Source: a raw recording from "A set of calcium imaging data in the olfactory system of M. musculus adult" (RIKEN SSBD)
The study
In vivo two-photon GCaMP imaging at several stages of the adult mouse olfactory system, comparing activity during nasal airflow (natural breathing, artificial sniffing or continuous flow) and during odors.

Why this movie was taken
It is one of several running-wheel recordings of mitral/tufted cells in the olfactory bulb, probably their dendrites in glomeruli (inferred). Thy1-line GCaMP6f gets brighter when calcium rises. Awake natural breathing is inferred from the file name, although the archive title says artificial sniffing. No odor is listed; sniff and running times are unknown. Narrow strips were scanned fast to follow single sniff cycles. Both panels show the same 493 x 24 µm strip, 0.66 µm per displayed pixel. Top, gray: lightly smoothed fluorescence. Bottom: dF/F against the mean of the whole movie (not a resting baseline), 5 µm blur: black no change, red +30%, yellow +80%, white +150% or more, blue -25%, cyan -50%. Detector offset is not subtracted. 428 frames, 0.035 s apart, cover 60.0 to 75.0 s of a 480 s recording. Motion and bleaching are uncorrected, so tissue shifts can mimic signal changes.

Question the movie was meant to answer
Does mitral/tufted calcium change over time in an awake mouse without a listed odor, and if so, where along the strip and with what timing?

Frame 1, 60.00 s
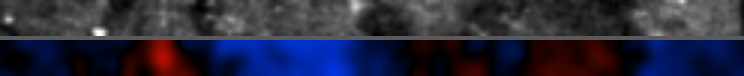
Mitral and tufted cells are the output neurons of the olfactory bulb. Each typically sends its apical dendrite into one glomerulus, where it meets sensory axons carrying a single receptor type, while periglomerular and short-axon cells shape that input. In other work, inhaled air alone can drive olfactory sensory neurons, at least partly because they are mechanosensitive [PMC7378796], and sniff bursts raise mitral/tufted fluorescence across the bulb of awake mice even in clean air [PMC3610170]. Breathing can therefore impose a rhythm on the bulb without an added odor. Firing and synaptic input let calcium into the dendrites, and GCaMP6f reports it, rising within tens of milliseconds and decaying over hundreds. The recording asks whether such activity appears in this awake mouse, and whether neighboring glomeruli share it.

At this moment the strip is unevenly active. A broad neuropil patch left of center, roughly 100 µm wide and so about the size of a glomerulus, sits about 15 to 20% below its own 15 s mean, as does, more weakly, the patch at the right end. Calcium there is probably between events, since both must be brighter at other times. A narrower zone just left of the large patch is about 10% above its mean, and about 20% at its core, and another toward the right is slightly raised. Separate glomeruli in different phases would explain this, but one frame cannot exclude tissue displacement, and the sniff phase is unknown.

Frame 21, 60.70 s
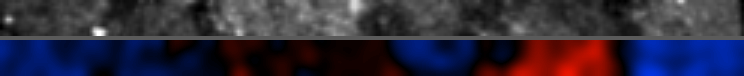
The output-neuron dendrites go through one brief, widely shared rise in calcium, after which the regions separate. The large patch left of center and the right-end patch, both below their means at the start, climb above them between about 60.18 and 60.25 s along with most of the strip, supporting the earlier reading that they were between events. The rise has two crests: the right end is strongest at 60.32 s, at about +18%, while the large patch (+19%) and its narrow left neighbor (+22%) are strongest at 60.42 to 60.46 s. By 60.56 s the right end and the far left are about 10% below their means. The dim zone right of center falls back near its mean at 60.53 s, then rises alone to about +18% overall, +30% at its core, by 60.70 s.

A shared inhalation reaching glomeruli with different delays could produce this sequence, but one cycle without a breathing trace cannot show it. Lateral movement stays around 1 µm or less and the compact bright spot at the far left keeps its brightness within several percent, arguing against a large shift or loss of focus. Adjacent regions moving in opposite directions also fit calcium better than movement.

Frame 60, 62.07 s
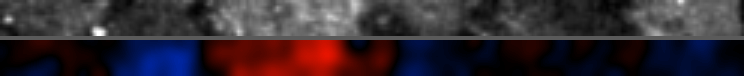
The dim zone right of center completes a calcium event of its own, and most of the strip then carries a small, fast beat. The zone peaks at about +27% at 60.74 s and is back near its mean by 60.88 s, while nothing comparable happens elsewhere. From about 60.8 s the zone just right of the large patch and the far left rise and fall together every 0.18 s or so, by roughly 10%, with crests near 60.81, 60.98, 61.19, 61.37, 61.55, 61.72 and 61.90 s. The large patch and its left neighbor rise together at 61.02 to 61.2 s, fall by 61.4 s and rise again at 61.72 s. They then diverge: by 62.07 s the patch is at about +17% and the neighbor at about −12%.

A beat of about 5.7 per second lies in the range of awake mouse sniffing [PMC7378796], so each crest may be an inhalation, though no breathing trace confirms it. Larger events in single regions then ride on the shared beat, probably through glomerulus-specific input or local inhibition. Left-side landmarks hold still, favoring calcium; fine structure changes at the right end, so tissue movement may contribute there.

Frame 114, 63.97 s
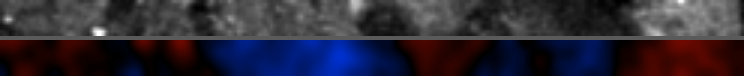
The large patch produces its largest calcium event, then a weaker plateau, and its left neighbor answers late with an event of its own. The patch jumps from about +10% to +30% between 62.39 and 62.46 s, stays near +30% (peak +34% at 62.63 s) until 62.70 s, and drops to about half that by 62.74 s. Smaller crests at 63.13 and 63.37 s keep it above its mean until about 63.5 s, and by 63.76 s it is at about −16%. The neighbor starts at −20%, begins to rise as the patch makes its 63.13 s crest, reaches +36% at 63.23 s, and is near its mean by 63.55 s; a second, smaller rise to +16% follows at 63.86 s, when the patch is low. The right end is raised at 62.28 s and again with the neighbor at 63.27 s.

A run of inputs, possibly rapid sniffs, could summate in the patch until drive stops or inhibition grows; the neighbor may need stronger or different input. Its rise of over 40% within about 0.15 s and slower decay are what GCaMP6f would report for a burst of firing. Steady far-left landmarks favor real calcium changes, though the bright spot on the patch's right edge also dims afterwards, so some focus change remains possible.

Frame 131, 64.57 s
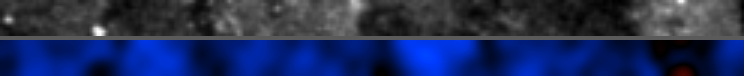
The right-end glomerular region is now the most active part of the strip, while the large patch stays quiet. Mitral/tufted signal at the right end comes in separate crests of nearly +20% at 64.11 and 64.29 s and about +12% at 64.46 s, then falls just below its mean by 64.57 s. The crests are 0.18 s apart, the spacing of the small shared beat seen beside the patch at 64.00, 64.15, 64.29 and 64.46 s, so this region is probably responding to the same repeated drive. Its landmarks hold still during the elevation, which makes calcium plausible. The large patch remains about 10% below its mean, so the two regions probably receive different input or inhibition.

After the 64.46 s crest nearly the whole strip declines together, and the zone just right of the large patch falls furthest, to about −22%. A lapse in sensory drive would let calcium clear everywhere at once. A focus change could also dim the strip, but the compact bright spots at the far left do not dim with the neuropil around them. The smaller sign flips at the far left belong to the shared beat or to noise, not to separate events.

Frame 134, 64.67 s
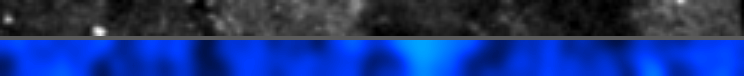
Calcium in the mitral/tufted dendrites keeps falling across the whole strip, so the output neurons are in a shared trough. The right-end glomerular region goes from about −5% at 64.57 s to −24% by 64.67 s, declining at each step. The far left sinks just as low, the large patch and its left neighbor reach about −20%, and the zone just right of the patch falls furthest, to about −33%. The small beat that had recurred every 0.15 to 0.18 s has produced no new rise since 64.46 s.

Sensory drive probably lapsed, perhaps in an unusually long gap between inhalations, leaving calcium to be cleared everywhere; inhibition could deepen the dip. A loss spread over about 0.2 s is fast but plausible for GCaMP6f. Sideways movement is under 1 µm, and the compact bright spots at the far left fade much less than the neuropil around them, which argues against a large loss of focus. A small axial drift remains possible, and without a breathing trace the link to sniffing is a guess.

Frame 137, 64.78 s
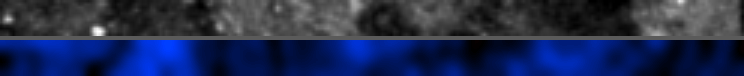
The mitral/tufted dendrites come out of the shared trough quickly but stay below their means, so this is a recovery, not yet a clear new event. The trough lasts through 64.71 s, with the right end slightly lower still. At 64.74 s the zone just right of the large patch, which had fallen furthest, has regained half of its loss, and the right end is climbing too. By 64.78 s both, along with the large patch, are about 5 to 7% below their means and the far left is at about −12%. The zone just left of the large patch does not follow and is still at about −20%.

Renewed sensory drive, perhaps the next inhalation after a long gap, could lift many glomeruli together within 0.07 s, a plausible GCaMP6f rise time; the lagging zone may receive weaker, later or more inhibited input. A brief axial shift could also cause a fast strip-wide fall and return, but it would not easily leave one zone low between two recovering neighbors, and the compact far-left spots change little. Calcium is therefore the better explanation, with a small focus contribution still possible.

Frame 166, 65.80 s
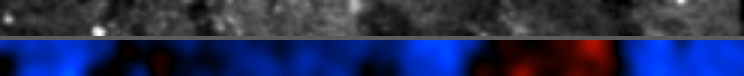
The mitral/tufted dendrites produce a staggered calcium event, led by the largest rise yet in the zone left of the large patch. That zone recovers from about −20% to +10% by 64.95 s, then climbs from 65.20 s to +40% within 0.1 s and peaks at +44%, about +60% at its core, at 65.37 s. It takes about 0.4 s to decay back to its mean. The right end peaks at 65.41 s (+23%) and the large patch at 65.48 s (+26%) and again at 65.62 s (+22%). The zone just right of the patch crests at 65.23, 65.48 and 65.62 s. After 65.62 s it declines without another crest, and by 65.80 s the far left, the right end and this zone are near −20%, while the right-of-center zone is still about 8% above its mean, as it was late in the first event.

A shared drive, probably inhalation, reaching glomeruli with different strengths and delays would give this order. The left neighbor now leads, so its lag in the last note need not mean weak input. Its fast rise and slow decay beside steady landmarks are typical of calcium. A focus change may add to the final broad drop, though the compact far-left spots hardly dim.

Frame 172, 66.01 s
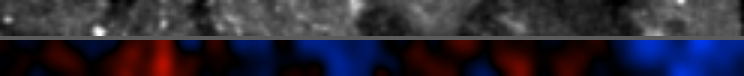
The mitral/tufted dendrites pass through a second shared trough, then recover one region after another. Calcium signal keeps falling in most of the strip until 65.87 to 65.90 s, when the right end is at about −32%, the zone just right of the large patch at −28% and the patch and far left at about −25%; the left neighbor only reaches −15%. As in the first trough, the small beat is absent during the decline: the zone right of the patch had its last crest at 65.62 s. That zone and the far left then rebound first, both reaching their means by 65.97 s. The left neighbor follows, at about +10% by 66.01 s and more at its core, while the large patch is about 4% low and the right end still about 14% low.

A missed or delayed inhalation would let calcium clear and the next one restart it, reaching glomeruli with different strengths and delays. The right end now lags although it recovered early from the first trough, so the order is only partly repeated.

The right-of-center zone stays slightly raised throughout, and an oblique process there brightens during the trough. That may be activity in the process itself or a small local focus change, so its elevation is less secure than the broad trough around it.

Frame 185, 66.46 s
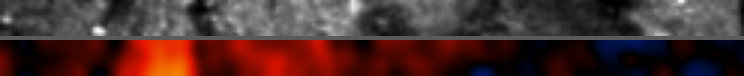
The mitral/tufted dendrites in the zone left of the large patch produce a second large calcium rise, nearly as strong as the one about 1.1 s before, joined more weakly by the large patch. After a slight lift of most of the strip at 66.04 to 66.08 s, both regions settle near their means by 66.22 s. At 66.32 s they are up together, the neighbor at about +26% and the patch at +22%; the neighbor then climbs to about +39%, over +50% at its core, by 66.46 s, while the patch dips to +7% at 66.39 s and recovers to +18%. The right end instead falls to about −17% at 66.36 s and is back near its mean at 66.46 s.

The three rises come 0.14 to 0.24 s apart, so successive inputs, possibly single inhalations, probably drive these two regions harder than the rest, and closely spaced firing builds calcium further in the neighbor. The patch shows the two inputs separately; in the neighbor they partly fuse. The neighbor's thin bright process and dark border stay in place while the neuropil between them brightens, favoring calcium over sideways movement. The right end changes its fine structure, so part of its dip may be tissue movement.

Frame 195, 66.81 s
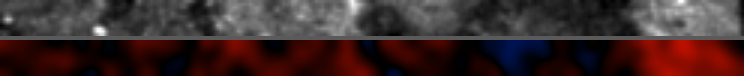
The zone left of the large patch is clearing its calcium as the right-end glomerular region becomes active, so the event passes from one group of output neurons to another. The left zone falls from about +31% at 66.50 s to +13% by 66.60 s, holds near +15% through 66.71 s and is near its mean by 66.81 s. This decay, slowed by a small rise at 66.64 s and with landmarks nearly still, fits GCaMP6f after firing wanes better than a focus jump. The right end goes from about −8% at 66.53 s to above its mean by 66.64 s, then rises to about +17% by 66.81 s. The far left and the zone right of the patch crest together at 66.60 s, and the zone right of the patch and the large patch again at about 66.8 s, continuing the small shared beat.

Glomeruli with different delays to a shared drive could explain the order, but the right end also followed the left zone's 65.37 s peak by only about 0.04 s, so timing is not fixed. The right end's compact bright spot fades and returns during its rise, so a little of that rise may be motion.

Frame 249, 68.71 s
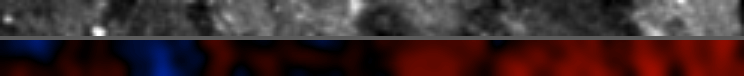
The output-neuron dendrites settle into a regular fast beat shared by most of the strip, while the zone left of the large patch drops out and goes quiet. Calcium in the zone right of the patch and the far left crests together about every 0.16 s, roughly 6 times a second, from 66.92 s through 68.71 s, by about 10% peak to trough; the patch and right end follow more weakly. The left zone shows almost none of it: it sinks to about −11% by 67.69 s, recovers briefly near 67.87 s and reaches −18% at 68.33 s. On the beat ride slower events. The right end is raised, up to +21%, from 66.92 to 67.45 s; the patch is raised from 66.96 to 67.27 s and again to +22% at 67.59 s, then falls to −9% by 67.83 s. By 68.71 s the right half is favored, at about +11 to +13%.

The beat matches awake sniffing rates in other work [PMC7378796], so it probably follows inhalation, but no breathing was recorded. Lateral movement has no such rhythm and the compact far-left spots do not beat, which argues against motion or laser flicker. The left zone probably lost effective drive through weaker input, adaptation or local inhibition.

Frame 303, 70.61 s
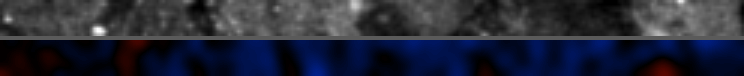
The right-end dendrites produce a sharp calcium event on top of a raised baseline, and the strip then quiets with small separate rises on the left. The right end stays about 10% above its mean from 68.82 to 69.48 s, jumps to +29% at 69.52 to 69.56 s and again to +24% at 69.70 s, and is below its mean by 69.91 s. The zone beside the large patch peaks with the second jump, at about +19%, and the patch is briefly up to +16% at 69.70 to 69.77 s. Patch and right end then fall together, to about −10% and −9% by 69.98 s. The patch and left neighbor rise to +16% and +12% around 70.19 to 70.26 s while the right end keeps falling to −17% at 70.29 s. By 70.61 s most regions lie slightly below their means.

The beat beside the patch continues through most of this, with crests 0.14 to 0.3 s apart, so drive probably persists while its effect differs between glomeruli. The left pair rising against the right end's fall fits separate glomerular input, or possibly inhibition between glomeruli, better than shared dimming. The right end's bright lower edge fades and returns with its dip, so focus change may deepen it.

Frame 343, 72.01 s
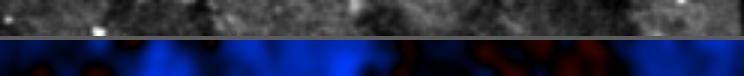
The large patch's mitral/tufted dendrites take up calcium twice in under a second, then go quiet with their left neighbor. The patch is up about 13% at 71.00 s, and the left zone follows at about +15% by 71.07 to 71.14 s. The patch falls to about −12% at 71.35 s while the right end is modestly raised, up to +11% at 71.49 s. At 71.56 s the patch rebounds to about +19%, but the left zone stays at about −10%. The patch is back near its mean by 71.66 s, and patch, left zone and right end then sink gradually to about −13 to −15% by 72.01 s.

The two patch events are 0.55 s apart, and the small beat in the zone to its right crests three times between them, so they are not successive beats: the patch answers only some of the shared inputs, and the neighbor only the first. Adaptation or local inhibition could gate this. Steady far-left landmarks and the opposite signs at 71.56 s favor calcium. The patch's right-edge bright spot dims where the final decline is deepest, so focus change may add to it.

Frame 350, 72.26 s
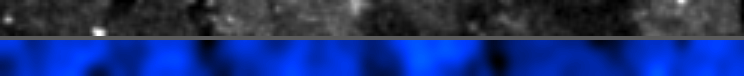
The mitral/tufted dendrites enter another shared calcium trough, but in stages. The large patch, left zone and right end are already about 8 to 12% low at 72.05 s, while the zone just right of the patch and the far left make one more small crest of the shared beat. No further crest comes. The zone beside the patch declines without interruption from about +6% to −26% by 72.26 s and the far left from +2% to −21%, while the patch, left zone and right end sink by another 10% and the right-of-center zone falls more modestly, to −14%.

Sensory drive probably lapsed, perhaps in a long gap between inhalations, with the later regions clearing calcium after the others. The zone beside the patch also fell furthest in the 64.6 s trough and was among the lowest at 65.9 s, so it may depend strongly on that drive. A loss spread over 0.2 s is plausible for GCaMP6f, and the staggered entry with steady landmarks disfavors one focus jump. Still, fine processes in that zone fade as it dims, so slow axial drift may contribute.

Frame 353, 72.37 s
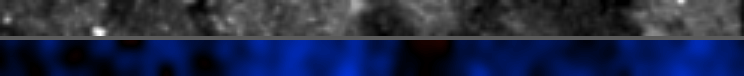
The mitral/tufted dendrites leave the trough unevenly, with the zone just right of the large patch and the far left recovering first, as they did in the 65.9 s trough. Both are still near −23% at 72.30 s, when the right end dips slightly further. They then regain most of their loss by 72.33 to 72.37 s, ending within 3% of their means. The large patch and right end stay roughly 12% low and the left zone about 7% low, so this is recovery more than a new event.

The rebound comes 0.32 s after the last small crest, about twice the usual spacing of the beat, as if one input had been skipped and the next had arrived. Renewed sensory drive, perhaps an inhalation, probably reaches these regions early or strongly; the repeated rebounds support that, without proving a link to breathing. A rise within about 0.07 s is plausible for GCaMP6f. The right end's compact bright spot disappears at 72.30 to 72.33 s and returns by 72.37 s, so brief tissue movement of under a micrometer probably contributes there, but the far-left landmarks hold still.

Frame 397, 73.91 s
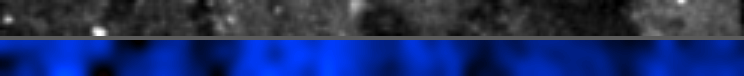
The mitral/tufted dendrites go through a broad, shared calcium rise and fall lasting about a second, with regional offsets. Most of the strip climbs from its trough to its mean by 72.51 to 72.54 s. The right end leads, reaching about +15% at 72.86 s and +22% at 73.14 s, while the large patch comes later, at +21% at 73.28 s. The left zone is still about 9% low at 72.86 s, is briefly up at 72.96 to 73.03 s, then rises last, to about +13%, and stays up until 73.59 s, after its neighbors have fallen. The zone right of the patch drops first, by 73.52 s. By 73.91 s the large patch is at about −21% and the far left and the zone right of the patch at −17 to −18%.

Shared sensory drive, perhaps several sniffs summing, probably lifted many glomeruli before lapsing; a change in arousal or running could also act. The late left zone again suggests separate input strength or inhibition. Focus change remains possible: the patch's right-edge spot brightens and dims with the strip, and a compact structure beyond the zone beside the patch appears at 73.14 to 73.38 s, outlasts the general fall at 73.67 s, then fades.

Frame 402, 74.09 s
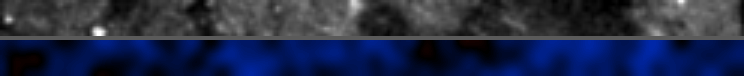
The mitral/tufted dendrites reach the bottom of their shared calcium trough and then recover almost together. The large patch, the zone just right of it and the right end keep falling until 74.02 s, to about −27 to −29%, and the far left is at −26% just before. By 74.05 s most of the strip has turned upward, and by 74.09 s the zone beside the patch and the far left are within 5% of their means, while the patch and right end remain about 10% low.

The last small crest of the beat beside the patch was at 73.77 s, so this rebound follows about 0.32 s later, again near twice the usual spacing. Renewed sensory drive, perhaps an inhalation after a skipped or slow one, probably ends the lapse, and the zone beside the patch again recovers furthest, as after the three earlier troughs. Its input may be early or strong.

The right-of-center zone dims too, to about −17%, and recovers only to −11%, so unlike near 65.9 s it shares the trough. The compact far-left spots dim by only about 10% at most while the neuropil there falls by 26%, which favors calcium, although the right end's compact spot weakens and returns and small axial movement may add to the change there.

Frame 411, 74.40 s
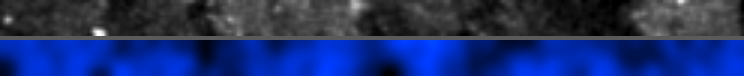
The mitral/tufted dendrites go through one short, uneven calcium rise and then drop into another shared trough. The recovery stalls at 74.12 s. The zone beside the large patch then edges above its mean by 74.19 s and reaches about +6% at 74.23 s; the right end reaches about +10% at 74.26 s and the large patch only about +4%, while the far left and right-of-center zone gain little. The left side sinks first, at 74.30 s, and the right end last; by 74.40 s most of the strip is 15 to 20% below its mean, with the zone beside the patch lowest.

A single inhalation probably drove the right end more than its neighbors before drive lapsed. The rise follows the previous rebound by about 0.14 s, close to the usual beat, and the lows at 74.02 and 74.40 s are about 0.4 s apart because no crest comes between 74.23 and 74.40 s. The fall takes about 0.15 s, rapid even for GCaMP6f. The patch's right-edge spot and, this time, a compact far-left spot dim with it, so axial movement probably contributes to this trough.

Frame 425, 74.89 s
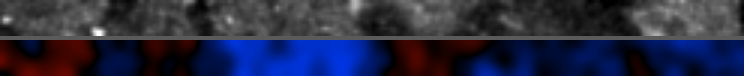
The mitral/tufted dendrites stay in a prolonged low-calcium state, and only some regions escape it. After slight recovery at 74.51 s, the large patch, the zone just right of it and the right end dip again at 74.65 s, all to about −25%, so 74.40 s was not the floor. By 74.72 s the zone beside the patch and the right end are within about 10% of their means. After another small dip, the far left and the zone beside the patch reach about +5% at 74.89 s, while the patch remains near −18 to −22%.

The zone beside the patch crests at 74.51, 74.75 and 74.89 s, so the shared beat resumes, perhaps as renewed inhalations, while the patch's glomerulus receives weaker drive or stronger inhibition. The patch's persistent low beside a rising neighbor fits local calcium better than strip-wide focus change. The 74.65 s dip is less secure at the right end, because the compact spot at the strip edge vanishes then and returns at 74.72 s, indicating slight tissue movement; the compact far-left spot, in contrast, stays close to its usual brightness.

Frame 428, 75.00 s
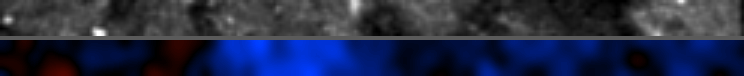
The mitral/tufted dendrites end the recording in a low-calcium state, because the small regional escape fades without becoming an event. The zone just right of the large patch holds about +4% through 74.93 s and is slightly below its mean by 74.96 to 75.00 s, while the far left slips back to around its mean. The large patch stays near −18% throughout. The right end briefly approaches its mean at 74.93 s, too little to separate from flicker.

This rise and fall has the size and duration of one cycle of the small shared beat, so the input proposed at 74.89 s was probably one more of these. The patch probably still lacks drive or is held down by inhibition; its right-edge spot stays bright, so focus loss alone explains its low poorly.

Over 15 s, calcium varies in two ways: the large patch, its left neighbor and the right end have large events at different times, favoring glomerulus-specific activity, and most of the strip except the left neighbor shares a beat of about 6 per second. The strip-wide troughs fall where that beat pauses. Small axial movement may exaggerate some of them, and without a breathing trace, sniff coupling is probable but unproven.

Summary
Mitral and tufted cells carry the olfactory bulb's output. Their dendrites collect receptor-specific sensory input in glomeruli, where local interneurons shape it, and GCaMP6f reports the resulting calcium with a lag. Two kinds of change run through the 15 s. First, most of the strip shares a small beat, about 10% in size and near 6 per second, clearest in the zone right of the large patch and at the far left and most regular from 66.9 to 71.7 s; the patch's left neighbor hardly shows it. Second, single regions have larger events at their own times. The right-of-center zone peaked alone at 60.74 s. The large patch held near +30% from 62.46 to 62.70 s. The left neighbor rose to +36% at 63.23 s, +44% at 65.37 s, its strongest event, and +39% at 66.46 s. The right end peaked at 64.11 to 64.29 s and at 69.52 to 69.56 s. Shared troughs near 64.7, 65.9, 72.3, 74.0 and 74.4 to 74.65 s came when the beat paused for about 0.3 s, and the patch ended low. The beat probably follows inhalation; separate inputs, adaptation and local inhibition probably produced the regional differences.

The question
Yes, calcium most probably changes over time without a listed odor. It does so at about 6 per second across most of the strip, nearly in phase, and over tenths of a second to about a second in single regions: the patch, its left neighbor, the zone to its right, the right-of-center zone and the right end. Movement does not explain the beat well: lateral shifts stay around 1 µm or less and have no 6-per-second rhythm, and a compact bright spot at the far left does not beat. The far-left spots also dim only about 6% on average when the neuropil around them falls by more than 15%, so the troughs there are mostly calcium; the 74.4 s trough, when a spot dimmed too, and the right end, whose fine structure changes, are less certain. Breathing and running were not recorded, so the rate fits awake sniffing (2 to 12 per second in other work [PMC7378796]) but coupling is not shown; stepping in head-fixed running mice occupies an overlapping band [PMC7046600].

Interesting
1. The large patch and its left neighbor sometimes rise together (66.32, 71.0 to 71.1 s) and sometimes separate (62.6, 71.56 s), and the neighbor has large events yet almost none of the shared beat. They may be different glomeruli, one weakly driven by airflow. Confidence that they dissociate is high; the cause is a guess. Map their odor tuning, record breathing, and block local GABA receptors.

2. The beat and the troughs may be one phenomenon: each trough is an uninterrupted fall of 0.2 to 0.25 s where a crest is missing, and the zone with the strongest beat falls deep and rebounds early. A skipped or slow inhalation would explain both. Confidence in the timing is moderate to high, in the cause moderate. Record nasal flow and running together, add a calcium-independent reference fluorophore, and occlude the nostril.

3. The patch's 62.46 to 62.70 s event lasts longer than one beat, and its 71.00 and 71.56 s events skip the beats between them. Summation of rapid sniffs, or a change of gain with arousal, could gate its response. Confidence in the measured events is high, in the cause low. Impose controlled airflow at several rates and compare with arousal.

